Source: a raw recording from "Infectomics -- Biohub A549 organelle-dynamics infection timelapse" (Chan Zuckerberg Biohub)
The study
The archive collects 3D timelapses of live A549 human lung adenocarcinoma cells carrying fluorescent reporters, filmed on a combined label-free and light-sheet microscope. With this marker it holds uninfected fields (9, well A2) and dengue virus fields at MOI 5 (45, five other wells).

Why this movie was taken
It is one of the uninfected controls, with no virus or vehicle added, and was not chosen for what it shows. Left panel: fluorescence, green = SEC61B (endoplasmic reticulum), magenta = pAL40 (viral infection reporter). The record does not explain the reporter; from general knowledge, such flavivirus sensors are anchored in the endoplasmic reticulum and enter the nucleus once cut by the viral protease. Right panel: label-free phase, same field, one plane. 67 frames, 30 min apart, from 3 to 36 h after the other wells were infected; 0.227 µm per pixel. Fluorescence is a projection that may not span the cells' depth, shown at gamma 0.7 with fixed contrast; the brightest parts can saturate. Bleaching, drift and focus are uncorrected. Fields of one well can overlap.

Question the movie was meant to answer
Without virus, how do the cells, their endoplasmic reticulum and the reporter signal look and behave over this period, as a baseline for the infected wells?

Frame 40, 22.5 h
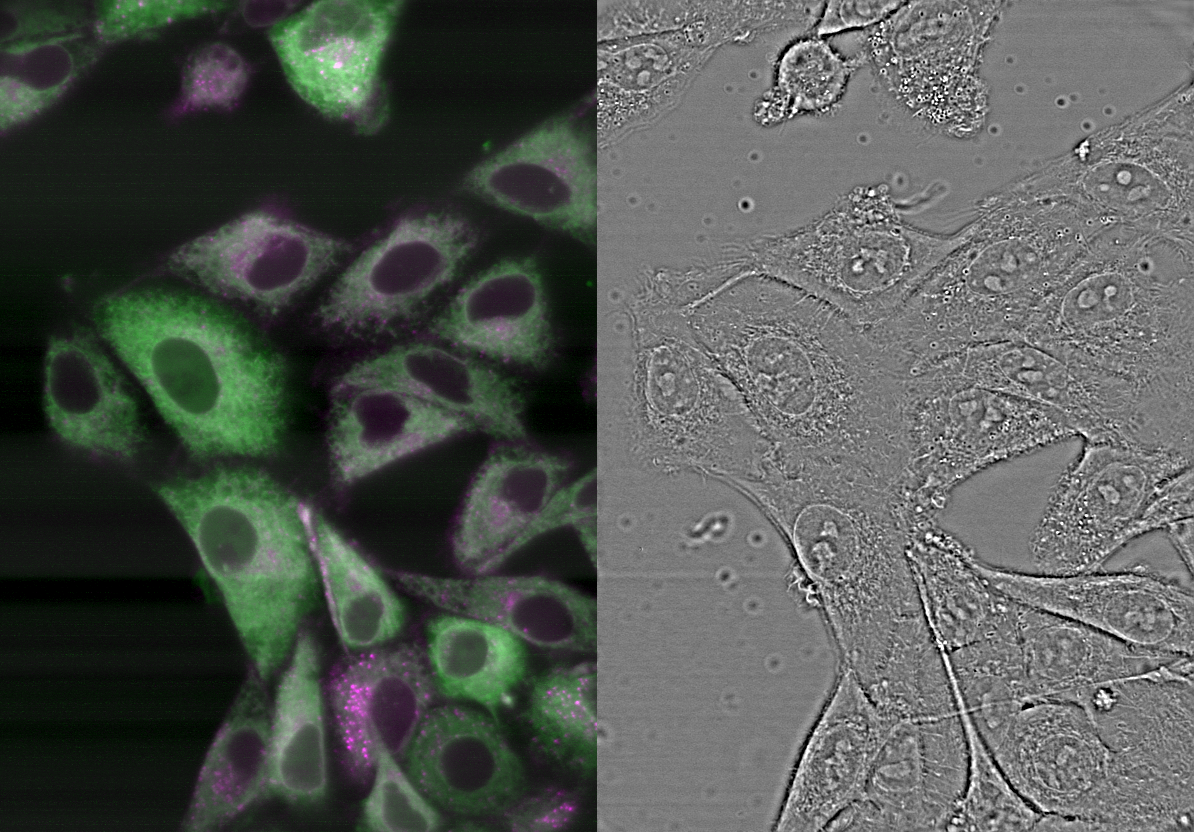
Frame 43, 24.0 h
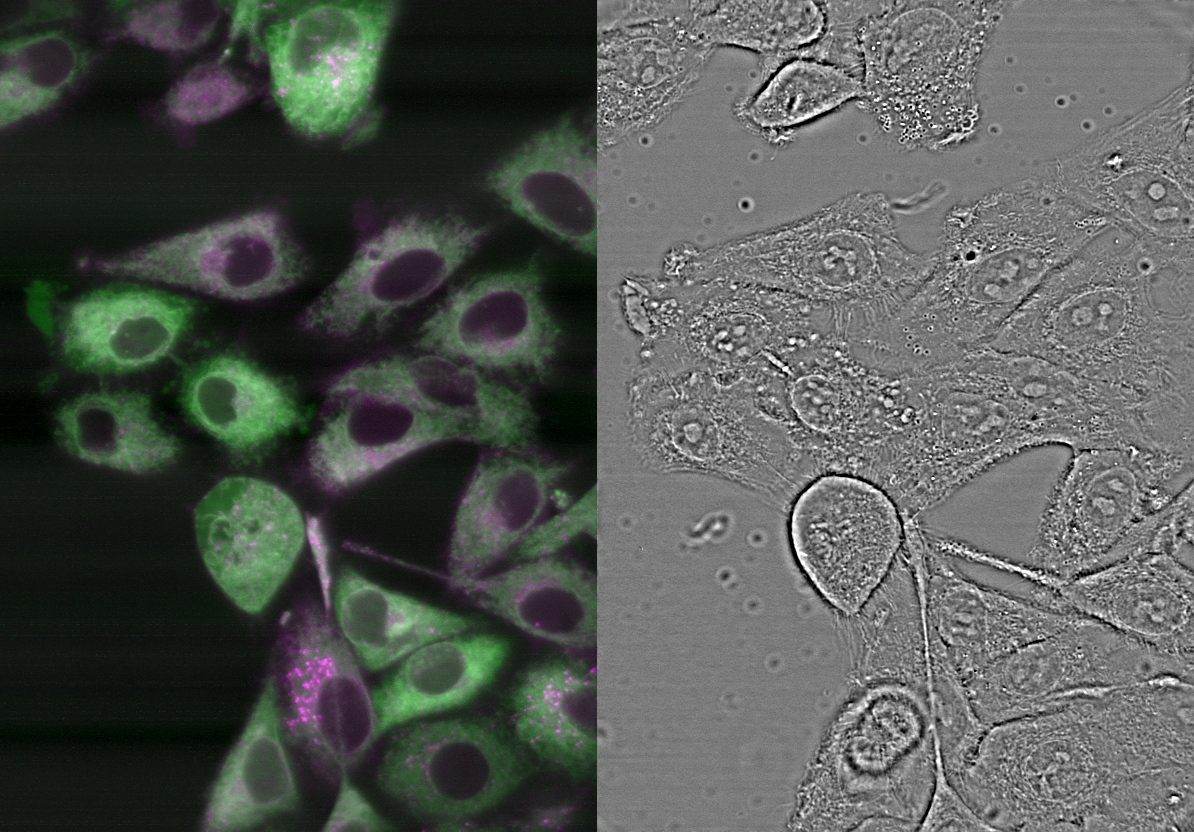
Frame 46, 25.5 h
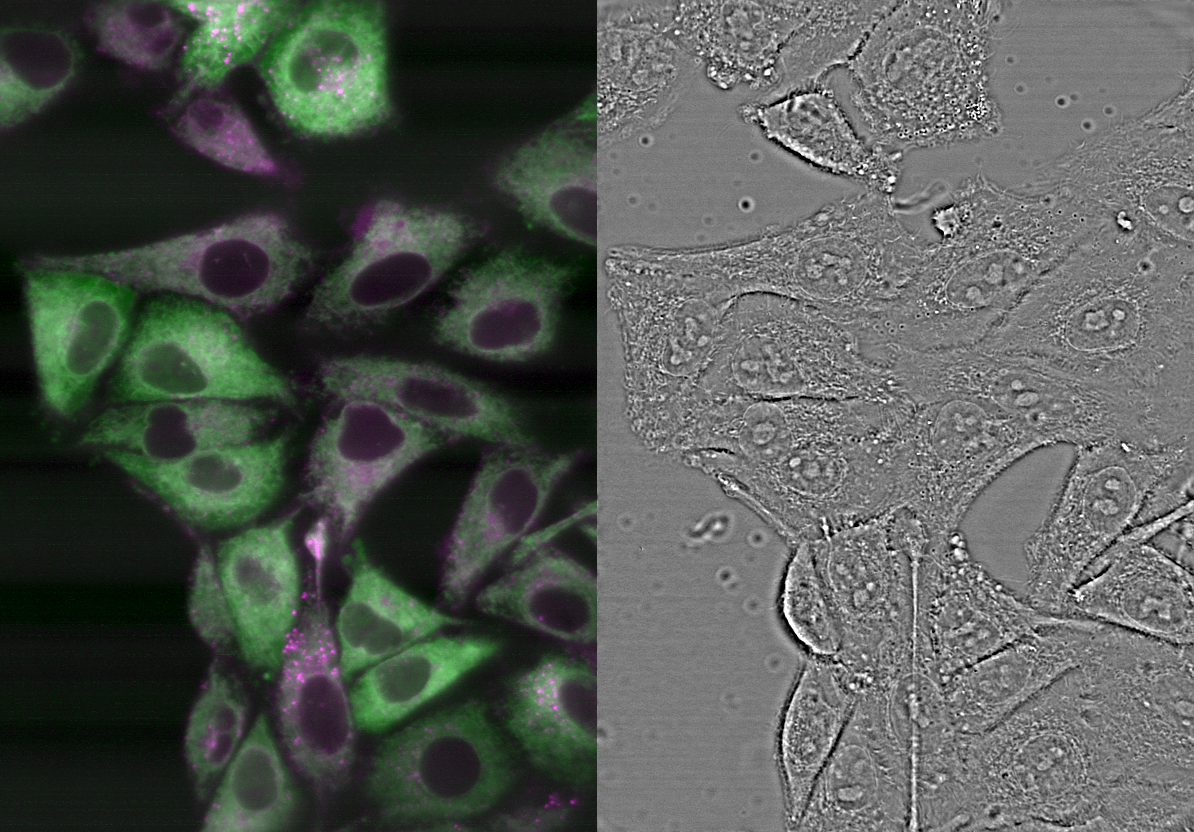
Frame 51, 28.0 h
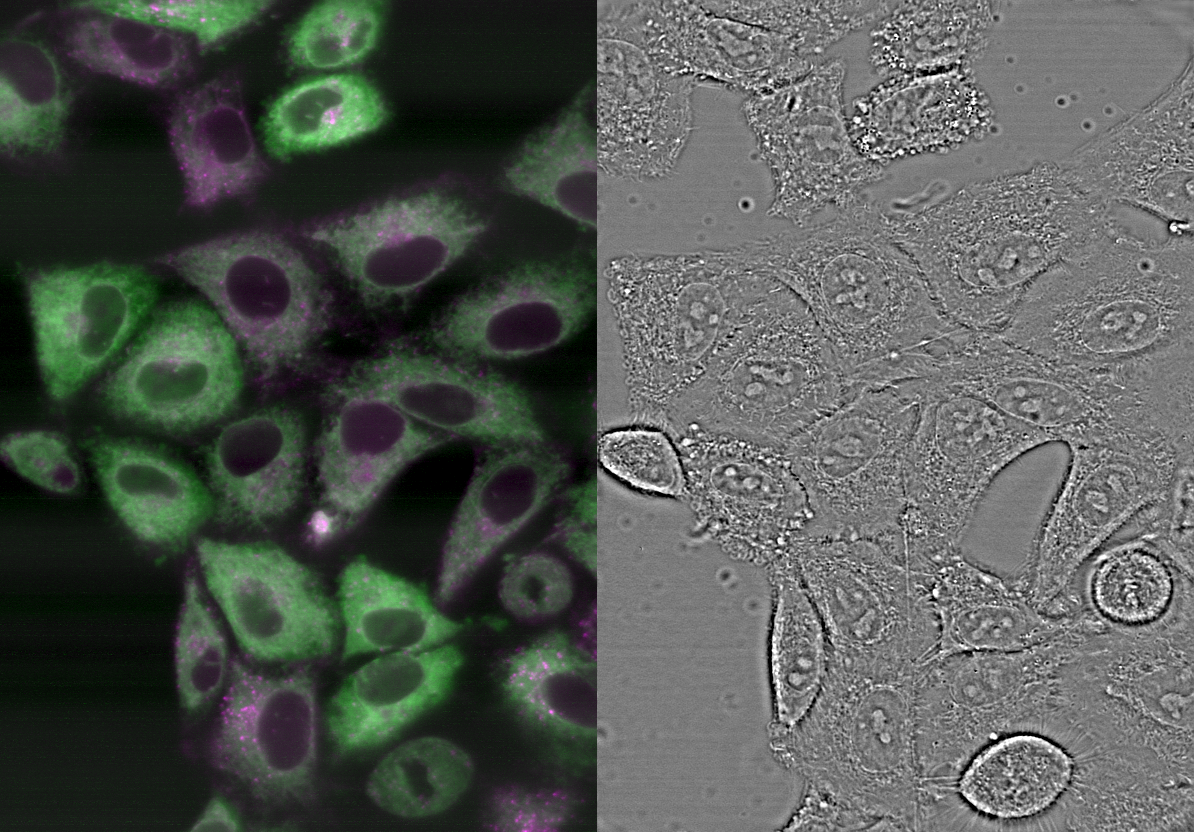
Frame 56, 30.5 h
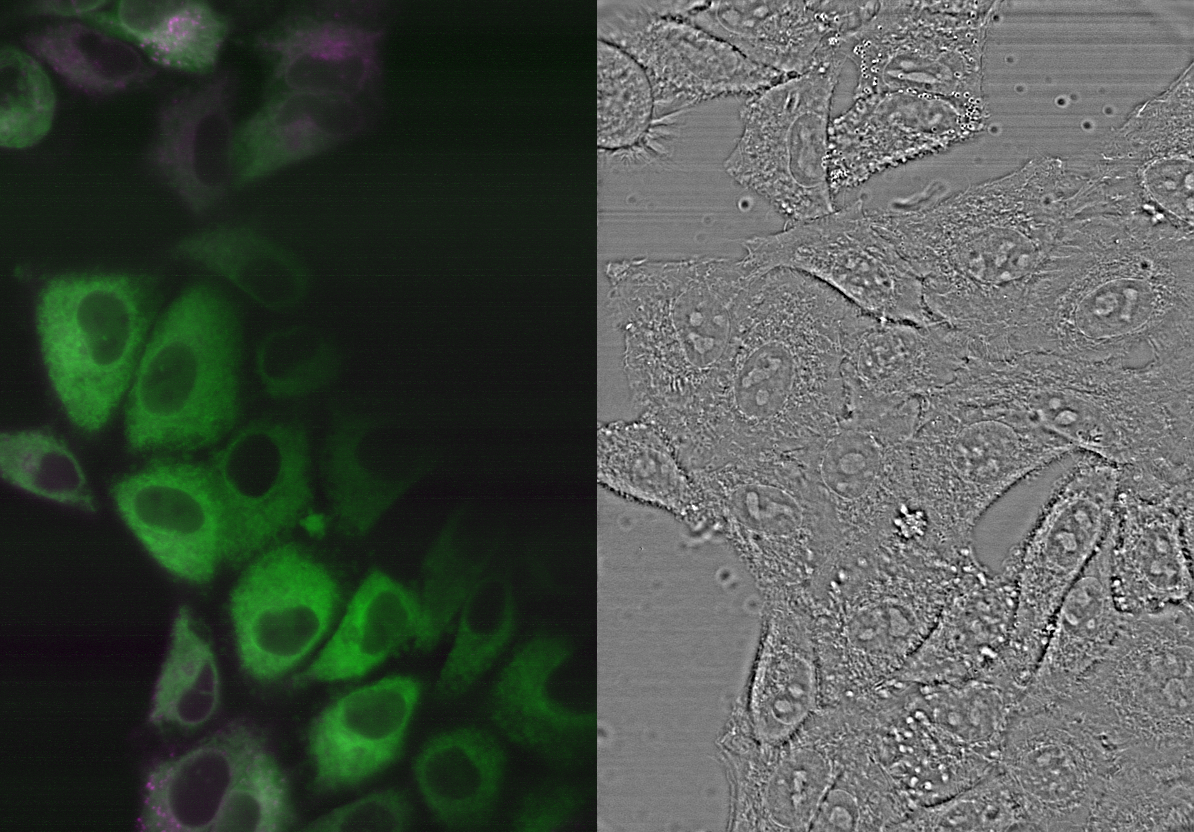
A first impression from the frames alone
A migrating cell leaves behind an ER-rich tail tip that rounds into a persistent vesicle cluster. Frames: a process rich in SEC61B and reporter appears at 21.5 h and stays as a taut strand while its cell moves off. Its tip swells by 25.5 h, is a compact lobed cluster by 26.5 h, and persists after the strand fades by about 28 h. Known: migrating cells can leave retraction fibres, migrasomes and torn tails. Inference: the tip was probably pinched or torn off. Its strong SEC61B signal is unusual, because most protrusion tips here are ER-poor. That suggests ER becomes trapped and concentrated in a tail that cannot retract.

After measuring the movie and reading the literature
A crawling cell leaves its stretched tip behind
In one event, the tip of a long arm of an uninfected lung cancer cell stayed in place after the cell crawled away, became a bright, bubbly blob about 4 µm wide carrying internal-membrane and reporter signal, and later lay within the outline of a neighbouring cell.

Two tests that the strongest reading needs could not be made. Tearing needs a 3D path with the source cell in view; uptake needs z-sections or a membrane marker. My substitute tests for uptake did not support it, except in the final frame. What follows is one event in one movie.

A SEC61B-bright cell, apparently one of a pair born at about 18.5 h, shows a process whose tip advances about 31 µm between 20.5 and 21.5 h (by eye). It thus seems to begin as an extension, not a tail, although part could have entered the projected depth. The cell body then leaves the field by about 25 h while the tip stays. Phase shows one line, about 60 µm long, from the tip across the reporter-rich bystander to the departing body. Floating debris or a dying source cell is therefore unlikely.

The line thins, and the tip becomes a spindle with ER signal and reporter puncta, then at 26 h a lobed body about 4 µm wide in both fluorescence channels and phase. Relative to the source body it is about 1.0-1.8 times as bright in SEC61B and 1.7-3.4 times in reporter. A rounded, thick object looks brighter in a projection, so the SEC61B rise may be geometric, and selective ER trapping is not supported. Thread fluorescence is low by 25.5 h; a phase line lasts until about 28 h. Breakage is inferred. At 29.5 h a short phase thread runs from the knob towards another neighbour, so attachment elsewhere is not excluded.

The knob stays in place to 36 h. It dims by about half in green excess before 32 h. From 32.5 h it lies within a neighbour's outline, and a dark rim is visible by eye at 34-36 h, as if in a vacuole. Against uptake, a neighbour's ER had overlapped the knob at 28.5 h and withdrawn, and seven of eight rim measures from 32.5 h match controls. After 33.5 h the signal does not fall beyond bleaching, so breakdown by the neighbour is not supported. A projection could produce the apparent inclusion, and I put uptake at 45%. It could not easily produce the lobed body, which also appears in the phase plane.

I saw no second persistent remnant in five other movies, but inspected only 30 of 73 detector tracks, so no frequency follows. The nearest opened paper reports tail breakage leaving fragments in infected endothelial cells (PMC4063953); ER material in migrasomes and migrasome engulfment are also known. What is left is a single ER-labelled time course in uninfected A549 cells.

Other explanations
(1) Large migrasome on a retraction fibre: for - tip position, lobed look, fibre loss; against - about 4 µm and formed by collapse of a thick, cytoplasm-filled process; no tetraspanin marker. 10-15%, partly a naming matter.
(2) Dying cell or floating debris: against - followed from the process of a cell that looked healthy until it left; under 5%. Death of the piece itself is untested.
(3) Still attached to a cell: phase line to about 28 h; at 29.5 h phase shows a short thread from knob towards another neighbour (frame 54), so contact or attachment elsewhere is possible; about 10-15%.
(4) Knob on or under the neighbour instead of inside it: about 55%, not excluded.
(5) Midbody or post-mitotic bridge: the process appears at least 2 h after division with a free tip; about 3%.
(6) Thickness effect of a rounded object in projection as the main reason for brightness: about 50%.
(7) Selective ER export under stress: no marker; about 5%, untested.

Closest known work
Nearest opened: PMC4063953. Endothelial cells infected with Bartonella mutants elongate when the rear will not detach, the thin link to the attached rear breaks, and the fragment crawls for a few hours, then stops. Same: thin link and a left-behind piece. Differs: infected, endothelial, actin label, true rear; here uninfected A549, ER label, a process apparently extended first, breakage only inferred.
PMC10826056 (opened): glioblastoma retraction fibres and migrasomes contain ER-associated proteins and are ER-Tracker positive. Same: ER material in left-behind structures. Differs: tetraspanin-marked, no single-remnant fate in the passages read.
PMC9786993 (opened): review; migrasomes are often engulfed by surrounding cells in culture. Here engulfment is unproven.
PMC12365025, PMC10718147 (search only): reviews on fibre rupture and absorption by neighbours. PMC4552846 (search only): cut anucleate fragments bleb.
Left as new: only one time course, with an ER label, in an uninfected A549 culture.

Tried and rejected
- Rim tests for uptake: not supportive except at frame 67.
- Breakdown or acid quenching after uptake: G does not fall after 33.5 h beyond bleaching; earlier R falls as much as or more than G.
- The fall at 32-32.5 h may partly reflect the background ring, which brightens when the neighbour arrives; half-maximum area is affected too.
- Search for repeats: incomplete (30 of 73 tracks).
- Field overlap by phase correlation: dominated by a fixed camera pattern, so overlap was neither shown nor excluded and the departing cell could not be followed.
- "Tail of a migrating cell": the process seems to be extended first, read by eye at 30 min steps.
- "Strand fades by about 28 h": true in phase; fluorescence fades by about 25.5 h.
- My first report's claims that the neighbour degrades the knob and that the event is rare are withdrawn.

